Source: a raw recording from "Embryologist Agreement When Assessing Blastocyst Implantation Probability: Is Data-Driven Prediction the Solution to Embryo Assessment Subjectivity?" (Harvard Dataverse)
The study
Embryologists and a data-driven model graded time-lapse videos of embryos for implantation probability, and the authors compared the assessments. There are no treatment or control groups. This embryo's grades and outcome are not given.

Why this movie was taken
It is one recording of many, not chosen for what it shows, and may be uneventful. It follows one living human embryo in a round microwell of a time-lapse incubator (EmbryoScope-type, inferred). Grey is label-free transmitted light at one focal plane, with no fluorescent marker; the large ring is the well wall. There are 480 frames, about 15.0 min apart, from 0.8 to 120.6 h on the instrument's clock (zero not stated; inferred: insemination). Frame 100 = 25.5 h, 200 = 50.6 h, 300 = 75.5 h, 400 = 100.5 h. No stimulus is recorded; insemination method, culture conditions and pixel size are unknown. The 629 source frames were resampled to even steps, and a later part without the embryo was cut. The video is compressed, shrunk and unregistered, with corner labels blanked. Abrupt whole-field changes of position, focus or brightness are probably instrumental.

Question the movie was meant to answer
How does this embryo's appearance change over about five days, which events can be seen, and when?

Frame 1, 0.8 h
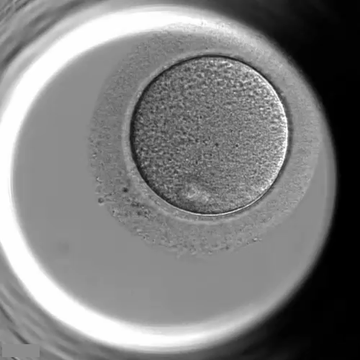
The system is a single human egg at the very start of development, still one cell inside its zona pellucida, the glycoprotein coat that will hold the daughter cells together. In human eggs generally, the sperm triggers calcium oscillations that release cortical granules and free the egg from metaphase II arrest. It then extrudes a second polar body, and two pronuclei form, migrate together and break down before the first cleavage at roughly a day. Early divisions run on maternal RNA and protein and partition the cytoplasm without growth. The embryonic genome takes over mainly around the four- to eight-cell stage, before compaction and blastocyst formation. The recording follows how far, and how regularly, this embryo moves along that path.

Now the cell is round and undivided, its granular cytoplasm packed with organelles, and it nearly fills the zona, leaving only a narrow perivitelline space. No pronuclei are visible, as expected this early, and neither polar body can be identified in this focal plane, so fertilization cannot be confirmed. A paler, smoother patch near the cortex may be an organelle-poor area or a polar body lying out of focus. The zona carries only scattered debris and no cumulus layer; such early stripping suggests sperm injection, though the method is unrecorded.

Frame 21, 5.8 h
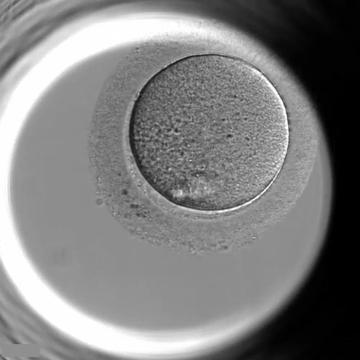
The egg is still one undivided cell and has not yet formed visible pronuclei. In injected human eggs, second polar body extrusion usually comes at about 3 to 4 h and pronuclei appear some hours later, so their absence at 5.8 h does not argue against fertilization.

The pale patch near the cortex stays in place throughout, so it is a real, lasting structure. From about 3.3 to 3.8 h it becomes broader and more irregular, with brighter pieces spread along the cortex. By about 5 h one of these is a small, bright, rounded body beside the patch, and it is still there at 5.8 h. The place and timing fit a second polar body emerging beside the first, above or below the focal plane, and make a mere reshaping of cortical cytoplasm less likely; extrusion itself is not resolved, so fertilization is suggested rather than confirmed.

Inside, dark granules become more distinct and change position between frames. Microtubules growing from a sperm aster could be moving organelles like this in preparation for pronuclear assembly, though small focus shifts also alter the texture.

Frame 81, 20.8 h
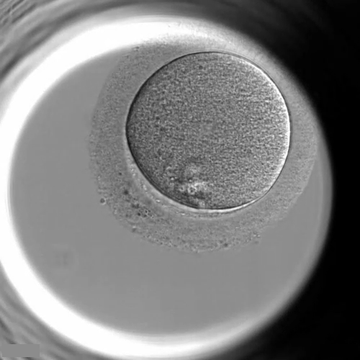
The egg has been fertilized and has completed its pronuclear stage; it is now a one-cell zygote, probably in first mitosis. Two pronuclei are faintly visible from about 7.3 h, already close together near the cell centre, and they enlarge and are sharply outlined well before 18.3 h. Two is the number expected from one maternal and one paternal genome. Their nucleolar precursor bodies, scattered at first, gather toward the shared border, where chromatin is also known to cluster in human zygotes, probably drawn by dynein on microtubules.

From about 9.3 to 10.3 h organelles withdraw inward, leaving a clear cortical halo, which is taken as a sign of microtubule-organized transport toward the cell centre (PMC8620661). Both pronuclei are still sharp at 19.8 h, are dissolving at 20.1 h and are gone by 20.6 h, and the halo fills in over the same hour, leaving evenly granular cytoplasm. Cyclin B–CDK1 activation, which dissolves nuclear envelopes and reorganizes microtubules, would explain both; no spindle is resolved.

The pale patch persists and now shows small rounded pieces, making overlying, perhaps fragmented polar bodies more plausible.

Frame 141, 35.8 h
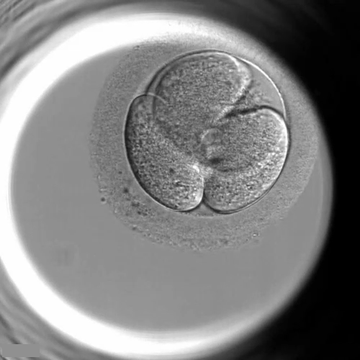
The zygote has completed two rounds of cleavage and is now at the four-cell stage. It divides at 22.8 to 23.1 h into two similar-sized blastomeres, whose outlines cross because they overlap in depth. This confirms that pronuclear loss, less than 3 h earlier, marked entry into mitosis.

The two-cell stage lasts about 12 h, typical of a human embryo cycle with DNA replication. From about 25.8 to 30.8 h a clear cortical rim appears in one blastomere, and by 33.3 h it has largely filled in. The zygote did the same before mitosis, so organelles probably redistribute with the cell cycle again; no nucleus is clearly resolved.

One blastomere has cleaved by 35.1 h while its sister is still a single large round cell; the sister then cleaves between 35.6 and 35.8 h. Four cells can now be followed, two of them partly hidden in depth, and the sisters divided less than an hour apart. Total volume is not visibly growing, and gaps open inside the zona between the rounded cells.

The pale patch shifts between 23.3 and 25.8 h, and rounded pieces now lie near the central junction, favouring polar bodies or fragments over fixed cortical cytoplasm.

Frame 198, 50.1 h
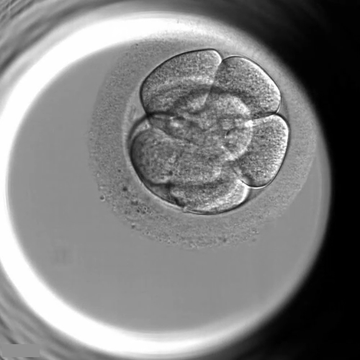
The embryo spends most of this interval in the four-cell stage, then makes its third round of cleavage and reaches roughly the eight-cell stage. From 38.3 to 46.3 h the blastomeres overlap in depth, and a fourth cell edge is visible behind the upper one, consistent with a tetrahedral packing. A faint round area in one cell at about 42 h may be an interphase nucleus; it is gone at 45.3 h, consistent with approaching mitosis, but focus could also hide it.

Division then comes quickly. The cell lying uppermost in depth cleaves first, between 46.3 and 46.6 h, about 11 h after the four-cell stage began, and others follow over the next 2 to 3 h while the daughters shift position. By 50.1 h at least six outlines can be followed, with seven or eight likely. The long pause followed by this burst fits one full cell cycle and fairly synchronous sister divisions. The cells remain individually rounded, so compaction has not begun. In human embryos major genome activation occurs around now, but this movie cannot show it.

Small bright pieces persist between the blastomeres and shift as they divide, consistent with polar bodies or minor fragments.

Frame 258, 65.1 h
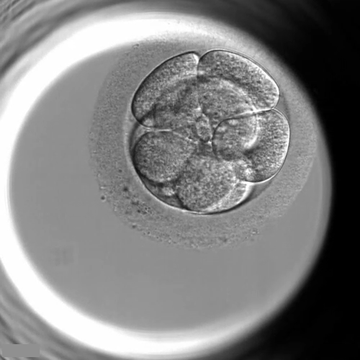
The embryo pauses at roughly the eight-cell stage, with no clear new cleavage over this interval. Between 50.1 and 52.6 h the newly divided blastomeres settle into a rounder, more orderly packing, with a large cell overlapping the others in depth. The same outer cells can then be followed to 65.1 h, supporting the earlier count of seven or eight. Such a pause fits a long interphase, when cells replicate DNA and, in human embryos generally, increasingly depend on their own transcription.

From about 57.6 h contacts change slowly. One lateral blastomere shows an edge reaching further inward, overlapping the deep cell, and the border it shares with its neighbour lengthens by 65.1 h. Actomyosin tension and E-cadherin adhesion could be starting to spread contacts, but cell shifting or focus could do the same. Deep clefts and separate outlines remain, so compaction is not established.

A small, outlined body now lies at the central junction, probably a polar body or fragment.

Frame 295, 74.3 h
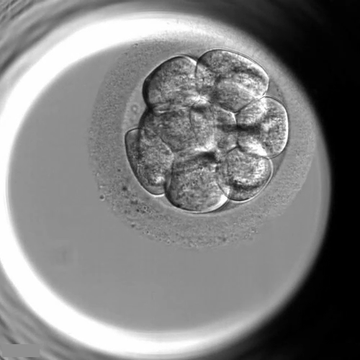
The embryo has left its long eight-cell pause and is in its fourth round of cleavage, with at least nine or ten outlines now visible and probably more hidden in depth. Little changes until 68.1 h, so the pause lasted about 18 h. Between 68.3 and 69.1 h the lower lateral blastomere is replaced by a narrow peripheral cell beside a broader inner one, through division or rearrangement. The upper blastomere beside it stays whole until 70.6 h, then gives way to smaller, overlapping outlines by 71.3 h. The clearest division comes between 71.3 and 71.6 h, when the large lateral cell on the opposite side becomes two, well separated by 74.3 h. Divisions spread over about 3 h suggest that cell cycles are drifting apart, as is usual at this stage.

Cells are rounder and clefts deeper, and a gap has opened beneath the zona. Mitotic cortical tension probably rounds cells and loosens contacts, so the lengthened border at 65.1 h was not the start of sustained compaction. Some outlines now lie centrally, but true inner cells cannot be confirmed in one focal plane.

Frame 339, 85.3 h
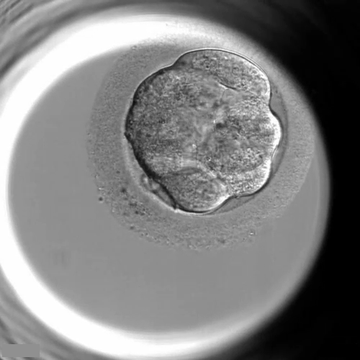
The embryo has compacted into a morula: its separate blastomeres have been drawn into one cohesive mass. First, the fourth round of cleavage continues. By 76.1 to 78.1 h smaller outlines fill the centre and the upper lateral cell overlaps another, making about a dozen cells likely. Cells stay rounded with deep clefts until 79.8 h. Contacts then spread by 81.6 h, and by 83.6 h the outer surface is nearly smooth and most internal borders have faded. In human embryos generally, actomyosin tension at the cell–medium surface drives this flattening, while E-cadherin holds the contacts; outer cells also begin to polarize, but neither is visible here.

By 85.3 h shallow clefts return and the upper and lower cells bulge again, while the opposite flank stays smooth. Local mitotic rounding or fluctuating tension could explain this partial relaxation; no division is resolved. Small bodies now lie outside the mass beneath the zona, probably fragments or polar bodies excluded from compaction.

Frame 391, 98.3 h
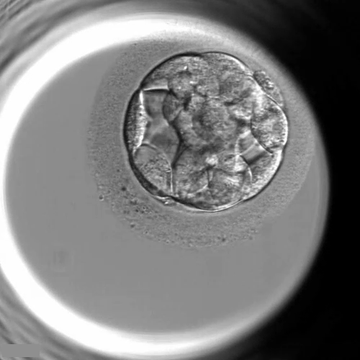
The morula has begun to cavitate and is becoming an early blastocyst. First, the upper cell that bulged at 85.3 h stays single until 86.6 h and shows two outlines from 86.8 h, and another rounded cell bulges beside them at 89.6 h. This makes local mitotic rounding a better explanation for the earlier partial relaxation. A lateral cell juts out beside a deep cleft at about 91 h, and by 92.3 h the surface is smoother again, so compaction is local and reversible until this point.

Many smaller cell outlines and narrow pale gaps appear inside by 94.3 h. By 95.3 to 96.1 h clear spaces separate cells, and by 98.3 h one large cavity and a smaller one lie on opposite flanks. In mammalian embryos generally, outer cells seal with tight junctions and Na⁺/K⁺-ATPase pumps sodium inward, drawing water; in mouse, small pockets then merge into one cavity. The outer cell beside the larger cavity is now thin, consistent with early trophectoderm, while central cells cannot yet be called an inner cell mass.

The embryo fills the zona more fully without clear expansion. A granular body outside the mass, visible from 96.3 h, is probably an excluded cell or fragments.

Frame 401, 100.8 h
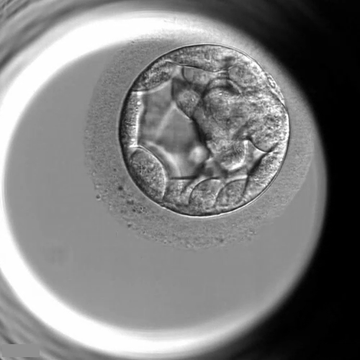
The early blastocyst is enlarging its cavity and now pushing outward. The larger cavity narrows briefly at 98.8 h, when a bordering outer cell rounds up, then widens steadily from 99.1 h. By 100.8 h it reaches along the lower flank, and the embryo is about 5% wider. Such growth probably means fluid entry now outpaces leakage through the tightening outer-cell seals.

Outer cells spread into an arc along the zona, consistent with trophectoderm being stretched by fluid pressure. The cell that rounded is replaced by two overlapping outlines at 99.1 h, and one rounded basal cell at 100.3 h by two at 100.8 h, so both probably divided, though depth could mislead.

Central cells detach from much of the wall and gather on the flank opposite the large cavity, making them candidate inner cell mass. The smaller cavity remains, with gaps opening around the cluster that may join the two. The excluded body is now flattened against the zona.

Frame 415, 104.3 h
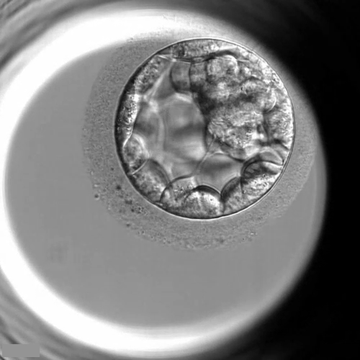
The blastocyst briefly contracts, then resumes its expansion. It is still about 2% wider at 101.8 h than at 100.8 h, but within half an hour it narrows by about 4%, losing roughly 12% of its volume if near-spherical, and it is back to its earlier width by about 103.3 h. The cavity becomes more cramped as thinly stretched outer cells shorten and bulge inward from 101.3 h. By then the large oval wall cell has been replaced by two smaller outlines, probably through division. Fluid leaking through a seal loosened by rounding cells, or actomyosin contraction squeezing it out, could explain this; no seal failure is visible. In human blastocysts, losses below half the volume are classed as contractions rather than collapse (PMC6993169).

Between 103.1 and 103.8 h the cavity reopens and the upper lateral wall flattens again. By 104.3 h the embryo is about 5% wider than at 100.8 h, and the zona is slightly thinner, consistent with renewed fluid pressure stretching both layers.

Central cells pack more tightly, and from 102.6 h a border separates them from the outer cells behind, strengthening the inner cell mass reading. A fluid space opens beneath them by 103.8 h, divided from the main cavity by a thin strand, probably a stretched cell process or membrane. Whether the spaces connect is unclear. Several basal outer cells remain plump, so trophectoderm stretching is still uneven.

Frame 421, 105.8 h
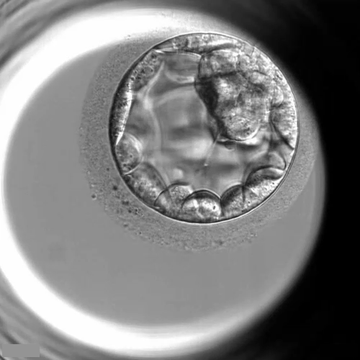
The blastocyst is expanding quickly as its fluid spaces become one continuous cavity. It is about 5% wider than at 104.3 h, roughly 17% more volume if it is near-spherical. Sodium pumping by the trophectoderm and the water that follows probably still outpace leakage, pressing the outer cells against the thinning zona.

The strand beneath the inner cluster spans to a basal outer cell at 104.8 h. From 105.1 h only its upper part is sharp, ending in a small bead, and this upper part stays straight and beaded through 105.8 h. It does not recoil, so its lower part has more likely left the focal plane than ruptured. This favours a thin cell process over a dividing membrane, and the main and lower spaces now look continuous around it. Thin cytoplasmic strings between inner cell mass and mural trophectoderm are common in human blastocysts (PMC9366165).

The central cells are compacting into a more convincing inner cell mass. The lobes jutting into the cavity at 104.3 h are drawn in by about 105.1 h, leaving a smoother, steeper face, probably through cell adhesion and cortical tension. The lateral wall is thin, but several basal outer cells remain plump.

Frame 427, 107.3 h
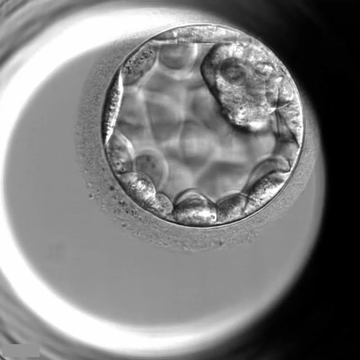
The blastocyst keeps expanding, and the tether between its inner cell mass and trophectoderm disappears from view. It is about 7% wider than at 105.8 h, roughly 20% more volume if near-spherical, so fluid entry still outpaces leakage.

The beaded strand persists, and by 106.8 h it lines up with a basal outer cell drawn to a point, while the inner cell mass is pulled into a sharp corner. Both ends therefore seem to be under tension. Between 107.1 and 107.3 h the strand disappears, the corner rounds off, and the pointed cell gives way to rounded outlines. Snapping followed by elastic and cortical recoil would fit this sudden change. But basal outlines and out-of-focus trophectoderm cells all change in the same step, so a shift of focus or a slight turn of the embryo could equally have taken the strand out of the plane.

The inner cell mass is now a smooth, compact cluster. Broad polygonal outlines across the cavity are probably trophectoderm cells seen face-on, while several basal cells remain plump.

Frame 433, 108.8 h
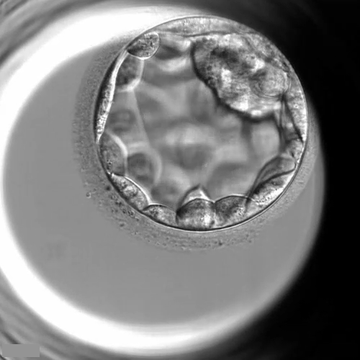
The blastocyst keeps expanding steadily, while its inner cell mass flattens and at least one trophectoderm cell probably divides. The embryo is about 6–7% wider than at 107.3 h, roughly 20% more volume if near-spherical, so fluid pressure is still rising or being relieved by stretch of the lateral wall, which is now very thin, and of the zona, which has lost about a third of its early thickness.

The plump upper lateral wall cell lengthens until 108.1 h, then gives way at 108.3 h to two rounded outlines separated by a clear border. Cytokinesis fits best, and would add cells to the stretching epithelium, though an overlapping neighbour could mimic it.

Between 107.8 and 108.1 h the inner cell mass abruptly broadens along the wall and becomes shallower. Spreading adhesion or wall stretch could cause this, but so could a slight embryo rotation. Thin processes still link its lower edge to the lateral trophectoderm.

A basal cell becomes pointed again from 108.3 h. No strand is visible, but a tether outside focus remains possible, so the strand lost from view at 107.3 h may not have snapped.

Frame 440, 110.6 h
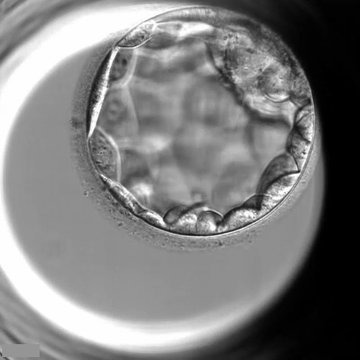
The blastocyst keeps expanding while its inner cell mass spreads against the wall and loses the thin processes beneath it. It is about 7–8% wider than at 108.8 h, roughly 24% more volume if near-spherical, so fluid entry still outpaces leakage. The upper lateral trophectoderm cell, rounded at 108.8 h, has been stretched into a spindle.

The processes linking the inner cell mass to the lateral trophectoderm persist to 109.3 h but are gone by 109.8 h, when a plump, rounded wall cell lies at their former anchorage. Detachment and recoil, or retraction as that cell rounded up, would fit. Other outlines change in the same step, so slight rotation or refocusing is also possible. By 110.6 h the inner cell mass is shallower, its lower corner drawn out to meet this cell.

A domed basal cell at 109.1 h is replaced by two rounded cells with a clear cleft by 109.6 h, so trophectoderm cells are very probably dividing as the wall stretches. The pointed basal tip leans over from 110.1 h and is lost by 110.6 h, with no recoiling strand visible. At 110.6 h a small dark body appears on the outer surface of the lateral zona; it may be cell material starting to leave through the zona, or debris.

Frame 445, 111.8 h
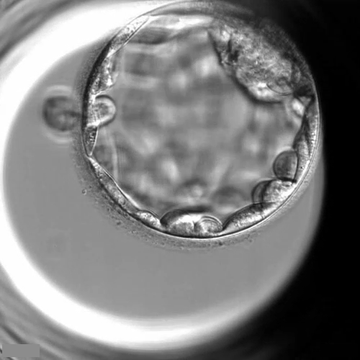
The blastocyst has begun to herniate through its zona, probably the first step of hatching. The small dark body on the lateral zona's outer surface at 110.6 h enlarges at 110.8 h, becomes a rounded body by 111.1 h and grows through 111.8 h, tapering to a narrow neck at the zona. Fluid pressure probably pushes part of a trophectoderm cell through a small opening, perhaps left by sperm injection or assisted hatching, though neither is recorded. At 111.8 h a rounded cell bulges inward directly opposite; it may be the same cell straddling the zona, or a neighbour in mitosis. The embryo is still about 3% wider, so the breach has not let the cavity collapse.

On the opposite wall, a domed trophectoderm cell is cleft by 111.6 h and has become two rounded cells by 111.8 h, clear evidence of cytokinesis. Above them, the plump cell at the former process anchorage is stretched thin. The inner cell mass stays compact, its lower face rounding slightly.

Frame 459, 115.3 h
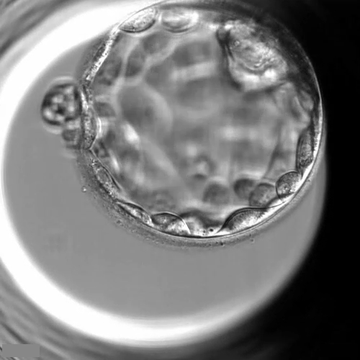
The blastocyst holds its cavity while the herniated piece behaves more like an expelled cell or cell fragment than a growing hatching front. The cell that bulged inward opposite it is flattened by 112.3 h. Outside, the body becomes lobed, then by 113.3 h rounded and coarsely granular. It swings away at 114.1 h, with small pieces between it and the zona, and is back against the zona by 114.3 h, with a pale, elongated second lobe below. This mobility suggests a thin tether, and the coarse texture possible stress or death. My reading of a first hatching step is therefore less secure, although a narrow breach may remain.

Width grows only about 1–2%, so fluid entry and leakage are probably nearly balanced. The inner cell mass narrows and projects further into the cavity, consistent with tighter adhesion, though a change of viewpoint could contribute.

Along the lower lateral wall, one broad, dim outline at 115.1 h gives way to two rounded outlines at 115.3 h. They lie out of the focal plane, so this may be a trophectoderm division or only a focus change; the two rounded cells beside them stay as they were.

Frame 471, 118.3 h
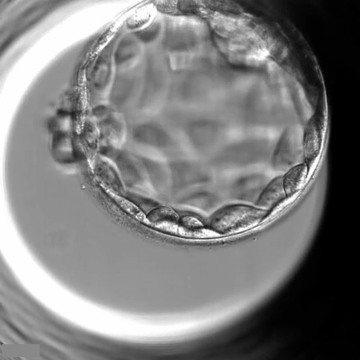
The blastocyst resumes expansion, and its inner cell mass comes to look flatter. Width grows about 3%, nearly all after 117.3 h, so net fluid entry has again overtaken leakage and no breach has emptied the cavity.

The inner cell mass, a steep block until 116.3 h, broadens from 116.8 h and becomes a shallow cap by 118.3 h. The zona is not turning: specks in it stay where they were, and the trophectoderm cells along the basal wall shift by only a degree or two inside it. Rotation within the plane therefore cannot explain the change. Spreading or wall stretch could, but so could a tilt out of the plane or a change of focus, since the cluster also becomes blurred.

The external body slides a short way along this stationary zona, as a loosely held piece would. It stays rounded and coarse until 117.3 h, then becomes lobed with small pieces beside it, consistent with fragmentation or loss of focus rather than a hatching front. A rounded cell bulges inward near it from 116.8 h and persists, perhaps a rounded trophectoderm cell. Face-on trophectoderm outlines settle into a steadier polygonal mosaic, while basal cells stay plump.

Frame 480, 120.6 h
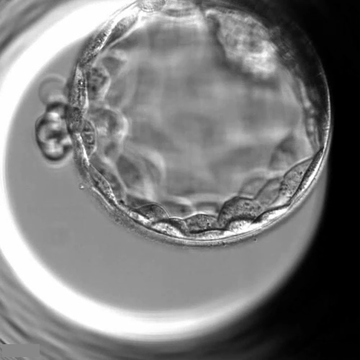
The blastocyst is still expanding slowly inside an intact-looking but very thin zona, and the recording ends before it hatches. It is about 2% wider than at 118.3 h, so fluid entry still slightly exceeds leakage; plump trophectoderm cells on the wall below the inner cell mass are drawn out thin by 120.3 h, consistent with stretch.

The external body moves and blurs until 119.3 h, then by 119.6 h appears as clustered, rounded lobes beside a pale, smooth vesicle that persists. Membrane blebbing of an extruded, possibly dying cell would fit. From 120.3 h a dark, granular bridge seems to join it to a wall cell, so a narrow breach remains plausible, although the body may only overlap the wall.

From 119.8 h the inner cell mass again projects as a steep, compact cluster. This reversal favours a changing viewpoint over true flattening. Specks in the zona still barely move and the wall cells shift only slightly, so the embryo may tilt within its zona, or focus may shift.

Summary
A fertilized human egg divides without growing until its cells adhere, seal and pump fluid to form a blastocyst. Here two pronuclei were visible from about 7.3 h and gone by 20.6 h. The zygote cleaved at 22.8–23.1 h, reached four cells at 35.1–35.8 h, began its third cleavage at 46.6 h and had about eight cells by 50.1 h. After a pause of about 18 h, divisions lost synchrony from about 69 h. The embryo compacted between 79.8 and 83.6 h, partly relaxed, then cavitated from about 95 to 98.3 h.

Fluid entry, probably driven by trophectoderm sodium pumps, then outpaced leakage. A brief contraction at 102.3 h cost about 12% of the volume and was recovered within an hour or so. The blastocyst ended about 50% wider than at 100.8 h, roughly 3.5-fold in volume if spherical, expanding fastest up to about 112 h. Central cells condensed into an inner cell mass while outer cells stretched and some divided. From 110.6 h a cell or fragment protruded outside the zona and later became lobed. Some late shape changes in the inner cell mass probably reflect tilt or focus, since the zona itself did not turn. Recording ended at 120.6 h without hatching.

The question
The movie answers it partly: the main sequence and its timing are clear, but cell counts and some late events are not. The undivided egg (0.8 h), rounded multicellular embryo (65.1 h), early cavity (100.8 h), expanded blastocyst (110.6 h) and thin-walled blastocyst with an external body (120.6 h) show the course. Intermediate frames show pronuclei (7.3–19.8 h), first cleavage (22.8–23.1 h), compaction (79.8–83.6 h), cavitation (95–98.3 h), a contraction (101.8–103.3 h) and two fairly clear trophectoderm divisions (109.1–109.6 h and 111.6–111.8 h). One focal plane hides overlapping cells, polar bodies and the site of any zona breach. Chromosomal health, lineage identity and implantation cannot be read from it.

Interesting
1. The zona thins more than stretching seems to predict, but only late. Until about 108 h its wall thins roughly as conserved volume would require. After that it falls further, to about a quarter of its early thickness by 118.3 h and perhaps a sixth at 120.6 h, against a predicted half. Human zona thinning is attributed to both mechanical pressure and protease dissolution (PMC12985992); matrix compression is another option. My confidence is moderate for the excess and low for its size, because the late edges are hard to see. Three-dimensional zona volumetry with and without protease inhibitors would test it.

2. Material leaves the zona from 110.6 h without cavity collapse, and another embryo in the same set also shows a body outside its zona during expansion. Trophectoderm may seal around extruding cell material, perhaps at an injection or laser opening. Extrusion is fairly sure; its source and viability are not. Membrane, tight-junction and death markers in three dimensions, plus the procedure record, would help.

3. A strand links the inner cell mass region to basal trophectoderm, and both ends look pulled at 106.8 h before it leaves view at 107.3 h. Such cytoplasmic strings are common in human blastocysts (PMC9366165), but whether they bear load is open. It may carry tension during expansion. My confidence is fairly high that it existed and low that it snapped. Membrane-labelled volumetric imaging and laser cutting in donated research embryos or mouse blastocysts could test recoil.

